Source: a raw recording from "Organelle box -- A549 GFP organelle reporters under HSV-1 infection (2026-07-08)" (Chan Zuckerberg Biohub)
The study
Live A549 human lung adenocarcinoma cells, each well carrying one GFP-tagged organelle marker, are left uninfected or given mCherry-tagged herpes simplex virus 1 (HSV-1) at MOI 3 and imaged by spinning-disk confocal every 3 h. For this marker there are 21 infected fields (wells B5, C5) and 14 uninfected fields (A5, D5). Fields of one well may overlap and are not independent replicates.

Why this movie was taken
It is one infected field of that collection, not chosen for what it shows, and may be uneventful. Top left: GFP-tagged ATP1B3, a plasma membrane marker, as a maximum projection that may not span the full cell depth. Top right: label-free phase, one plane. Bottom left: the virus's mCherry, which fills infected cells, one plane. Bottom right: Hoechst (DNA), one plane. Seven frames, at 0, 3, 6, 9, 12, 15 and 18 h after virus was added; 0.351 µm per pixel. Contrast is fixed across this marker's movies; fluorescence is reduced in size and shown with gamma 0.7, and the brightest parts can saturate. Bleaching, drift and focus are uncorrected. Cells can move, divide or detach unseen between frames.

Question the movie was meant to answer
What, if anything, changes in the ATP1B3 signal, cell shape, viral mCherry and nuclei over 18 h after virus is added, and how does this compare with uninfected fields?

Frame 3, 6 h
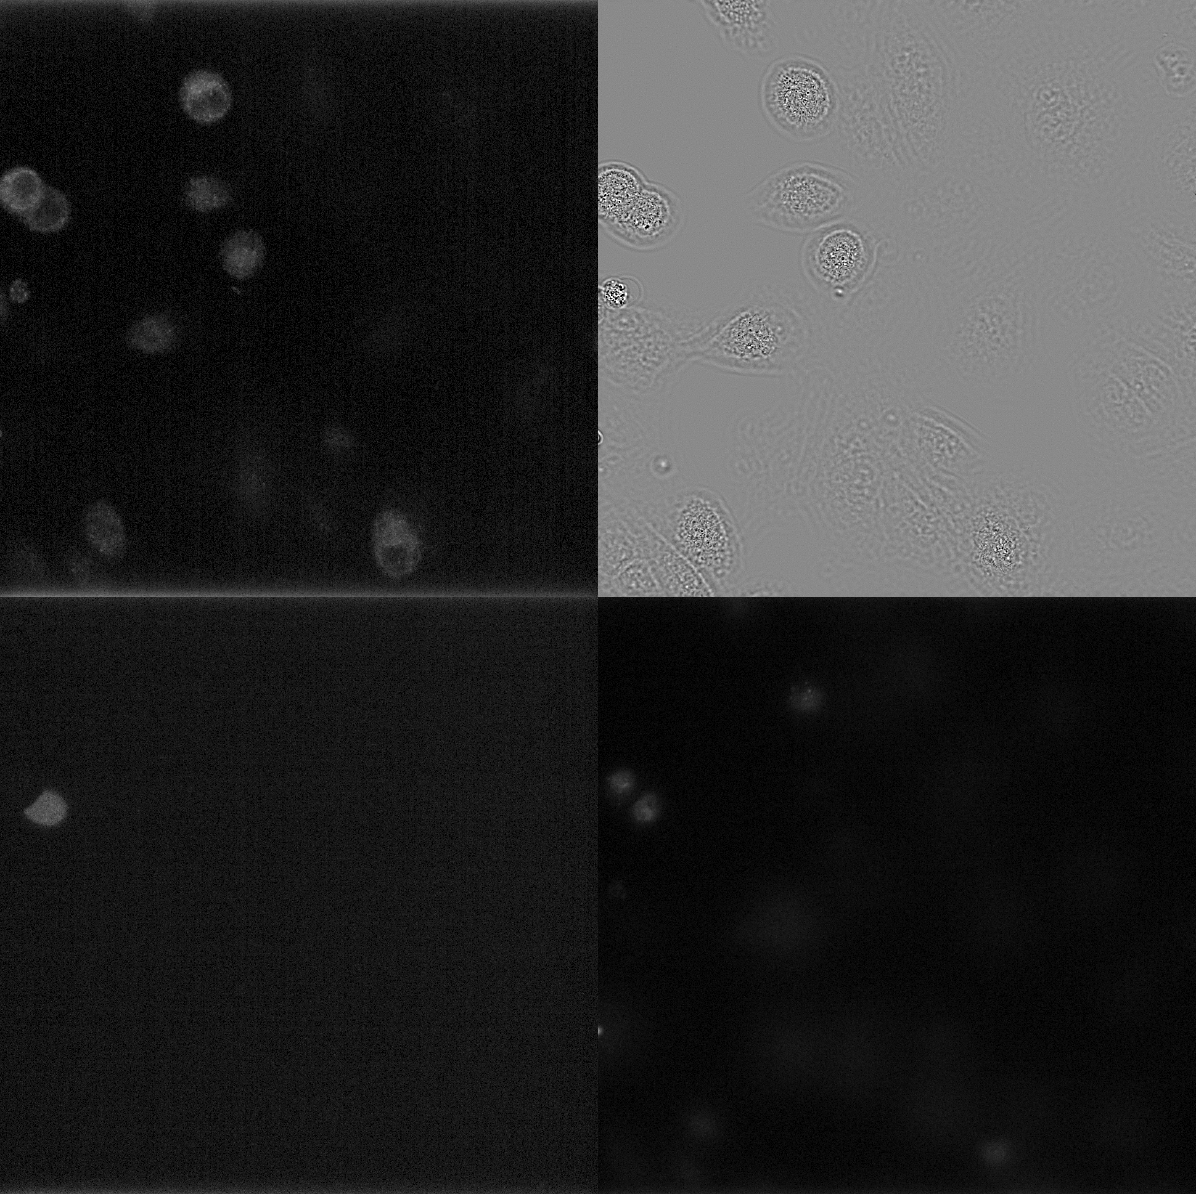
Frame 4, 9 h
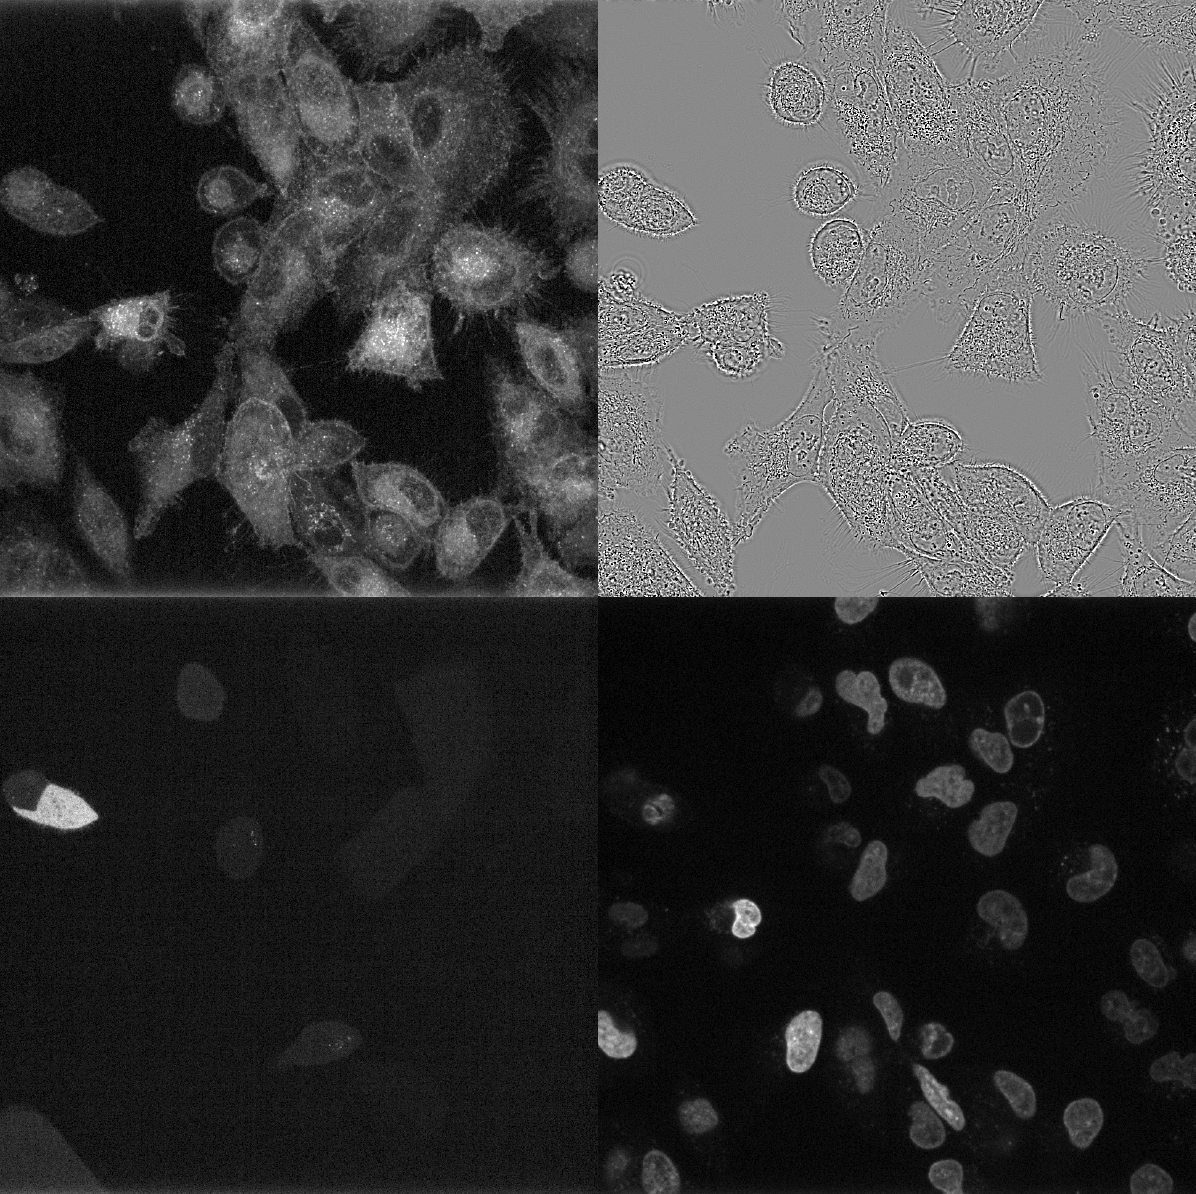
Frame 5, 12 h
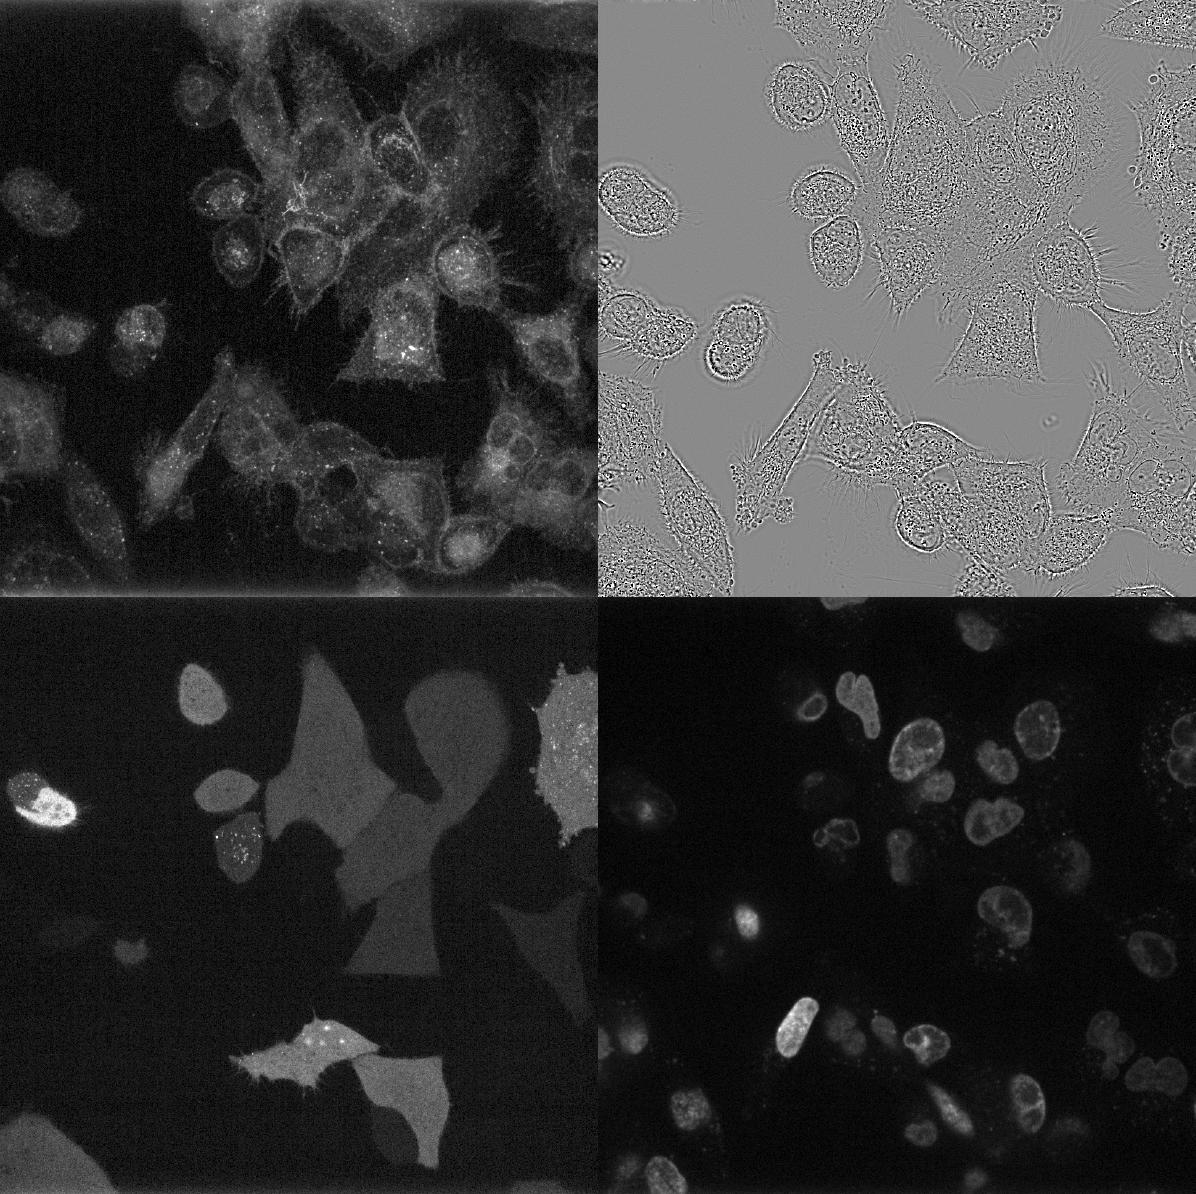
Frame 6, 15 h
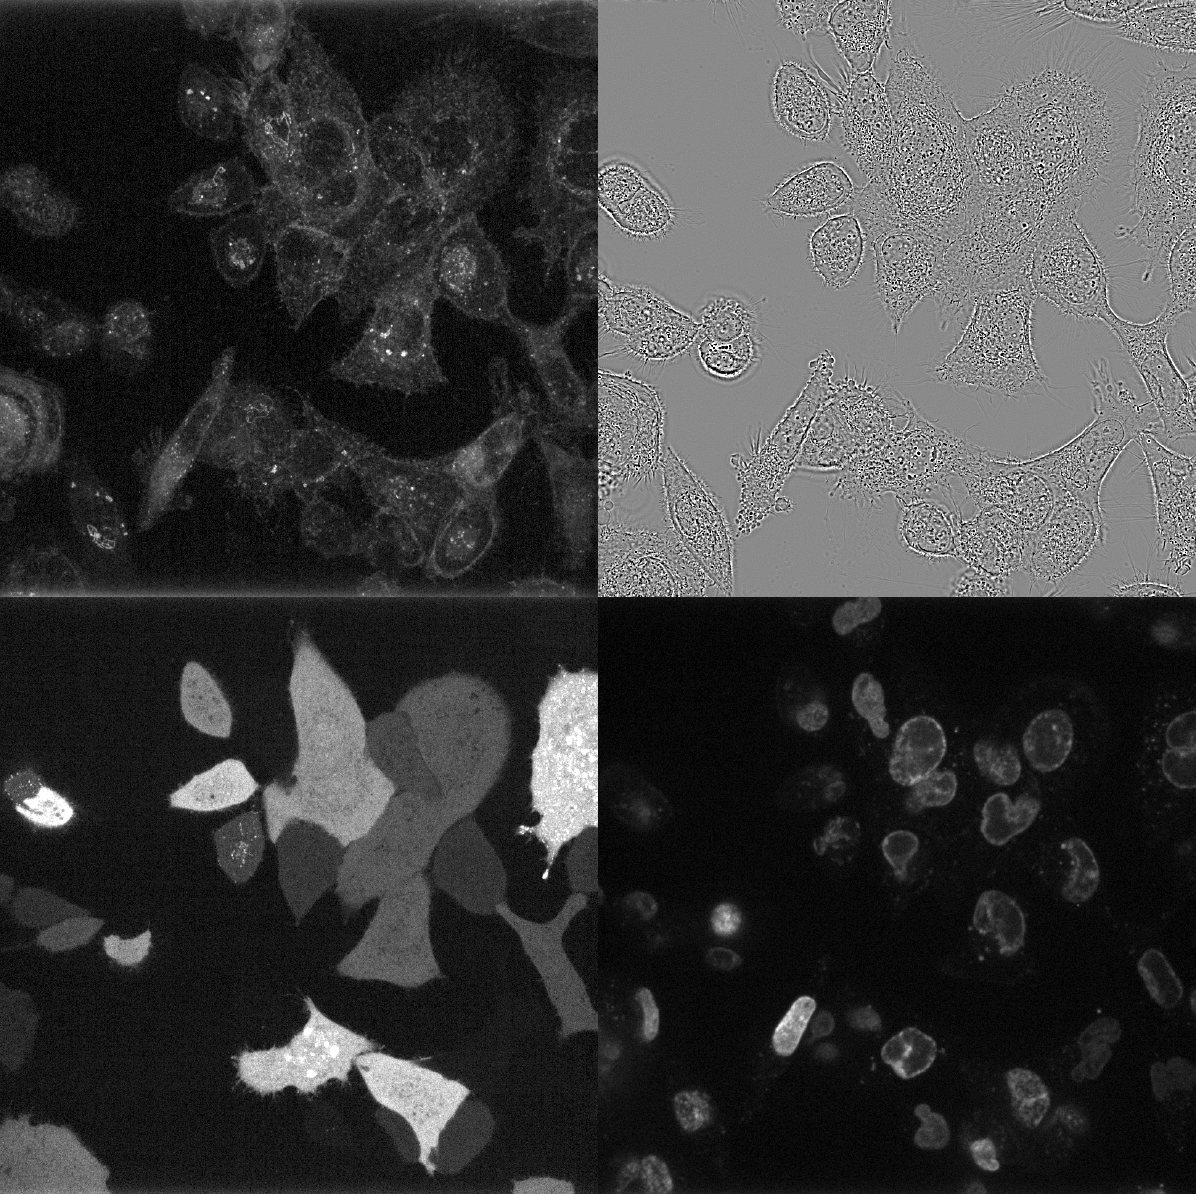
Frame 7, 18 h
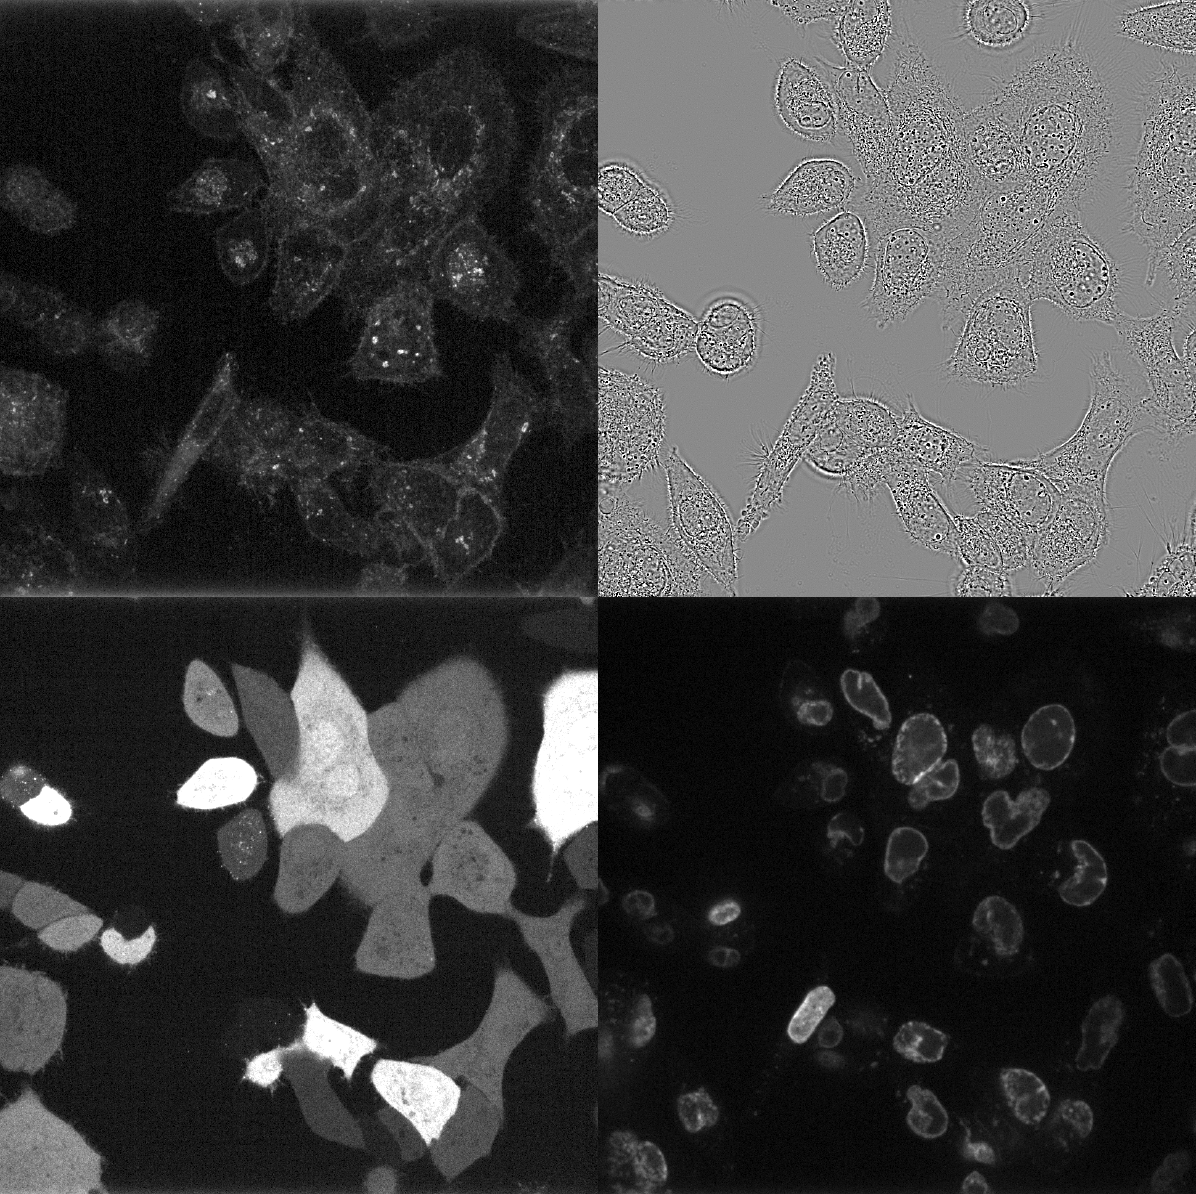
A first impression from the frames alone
ATP1B3 loss runs ahead of the viral reporter and includes mCherry-dark cells. Seen: ATP1B3 over the cells is about half its starting level at 9 h, when most cells have little or no mCherry, and about a quarter at 18 h; usable uninfected fields keep 80-90%. Established: HSV-1 host shutoff can begin with incoming virion proteins, before much late reporter. Inference: the pump subunit may be lost through an early viral action, or through a response spread from infected neighbours. The unusable 6 h frame hides the onset, and the reporter may simply be late or insensitive.

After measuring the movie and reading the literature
Pump protein fades before virus glow appears
In four filmed fields of lung cancer cells given herpes virus, a tagged surface-pump protein had fallen by at least a quarter at nine hours in 44 of 56 tracked cells with no visible viral glow, against 8 of 33 cells in one uninfected field; 12 of the 56 had not faded that far.

The tests that would settle this claim, an early viral marker in mCherry-dark cells and a mock-inoculum control, are not in the dataset. What follows is a timing result, not a mechanism.

ATP1B3 is a beta subunit of the sodium pump. In A549 cells given HSV-1 its GFP-tagged form fades before most cells show viral mCherry. At 9 h, 44 of 56 tracked dark cells in four infected fields were below 0.75 of their own 3 h level, against 8 of 33 cells in one uninfected field. In the main movie mean GFP falls to 52% at 9 h and 21% at 18 h, while mCherry covers 14% and 73% of cell area. Control falls to about 80% by 18 h in tracked cells. The second control is unusable, so the comparison rests on one field.

The main movie's 6 h frame is out of focus, but in the other three infected fields the fall is clear by 6 h: 0.74 of the 3 h level against 0.95. The main movie is the weakest case: 39% of its dark cells were above 0.75 at 9 h, and a strict subset of seven kept 0.88.

Two findings pull apart. Loss does not follow reporter onset, and cells that never turn red fade as much; that could mean a late reporter, or an effect on uninfected cells. Yet two hand-picked late or never-red cells kept GFP beside fading neighbours, while a third halved before turning red. Imperfect tracking may also hide a weak link to onset.

The simplest reading is that most dark cells are infected and the reporter is late and variable; 42 of the 56 did turn red. But 16 of 85 tracks never did, more than MOI 3 predicts, so a bystander or inoculum effect stays open.

The GFP is a maximum projection that may not span the cells, not total protein. Rounding, focus and bleaching could supply part of the fall, and Hoechst also dropped faster in infected cells. They are unlikely to supply all of it, since flat cells fade while others stay bright in the same frames.

The nearest paper opened, PMC6070287, shows vhs-dependent shutoff in HSV cells lacking detectable viral protein; PMC3838292 shows vhs-linked loss of a membrane protein; PMC7539533 shows surface remodelling through pUL56. What is left as new is the live timing for ATP1B3, with the caveat that proteomic tables were not available. Shutoff and active removal cannot be separated here.

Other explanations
1. Bystander signal, or an effect of the inoculum, on uninfected cells (about 15%). For: never-red cells fade as much as red ones; no correlation with onset; a small early excess fall from 0 to 3 h. Against: two dark cells beside fading ones kept GFP. Mock handling is not described, and no test here excludes this.
2. Stress-driven loss of the pump beta subunit, as beta1 in A549 under high CO2 through TRAF2 (PMC8283768), about 5% as main cause. Not tested.
3. Optical causes: bleaching, focus, rounding, or a maximum projection that misses depth or weights the brightest plane (about 10% as main cause, likely a part of the fall). For: infected Hoechst fell to 0.66 at 6 h and 0.60 at 9 h, control 0.94 and 0.98; infected cells shrink and round, so a projection, which is not total protein, can change without protein loss. Against: flat cells also fade, four movies agree, some cells stay bright in the same frames, and covered area and mean fall together.
4. Dark cells are faintly positive. Paired test: no rise from 3 to 9 h (0.0014 to 0.0009). Expression below 8-bit sensitivity or outside the single plane remains possible, and would join the best reading.

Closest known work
Nearest, PMC6070287 (opened in passages): in HSV spread, cells around a focus show profound vhs-dependent translation shutoff with no detectable VP5, and a broad zone likewise with ICP4 as marker. Same: host effect before detectable viral protein, cell by cell. Differs: new synthesis in fixed cells. Left as new: the live fall of one tagged membrane protein, ATP1B3, timed against a reporter in the same cells.
PMC3838292 (opened in passages): HSV-1 depletes the membrane protein tetherin by 18 h, vhs important. Differs: protein, HeLa, endpoint.
PMC7539533 (opened in passages): HSV-1 time-course proteomics in HaCaT, 496 human proteins down; surface profiling at 6 h with and without pUL56. ATP1B3 did not appear in the text passages; its supplementary tables, which may list it, were not available. Differs: bulk, no reporter timing.
PMC13644772 (opened in passages): pUL56 removes ion channels from neurons; no ATP1B or ATP1A passage found.
PMC10901367 (opened in passages): immediate-early and late reporter timing varies between single cells; no host protein followed.
PMC8283768 (opened in passages): Na,K-ATPase beta1 degradation in A549 under high CO2; no virus.

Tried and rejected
Bleaching alone: control falls far less. Dilution by spreading: infected area shrinks while mean GFP falls. Whole-mask pixels showing dark areas dimmer than red at 12-18 h: dropped because margins and debris fill the dark class; per-nucleus rings show similar medians. First mCherry test suggesting a faint rise in dark cells: rejected for unequal offsets; the paired test shows none. Hoechst core/edge ratio as a stand-in for infection at 9 h: inconclusive. At 18 h, redder cells held slightly more GFP (rho 0.27, p=0.016): against a dose-like link between reporter and loss. Tracking is automatic and was checked by eye in two movies; GFP rank agreement from 3 to 9 h is only 0.53, some tracks share a cell or swap, and the main movie bridges a lost frame. The near-zero correlation is therefore not proof of independence.

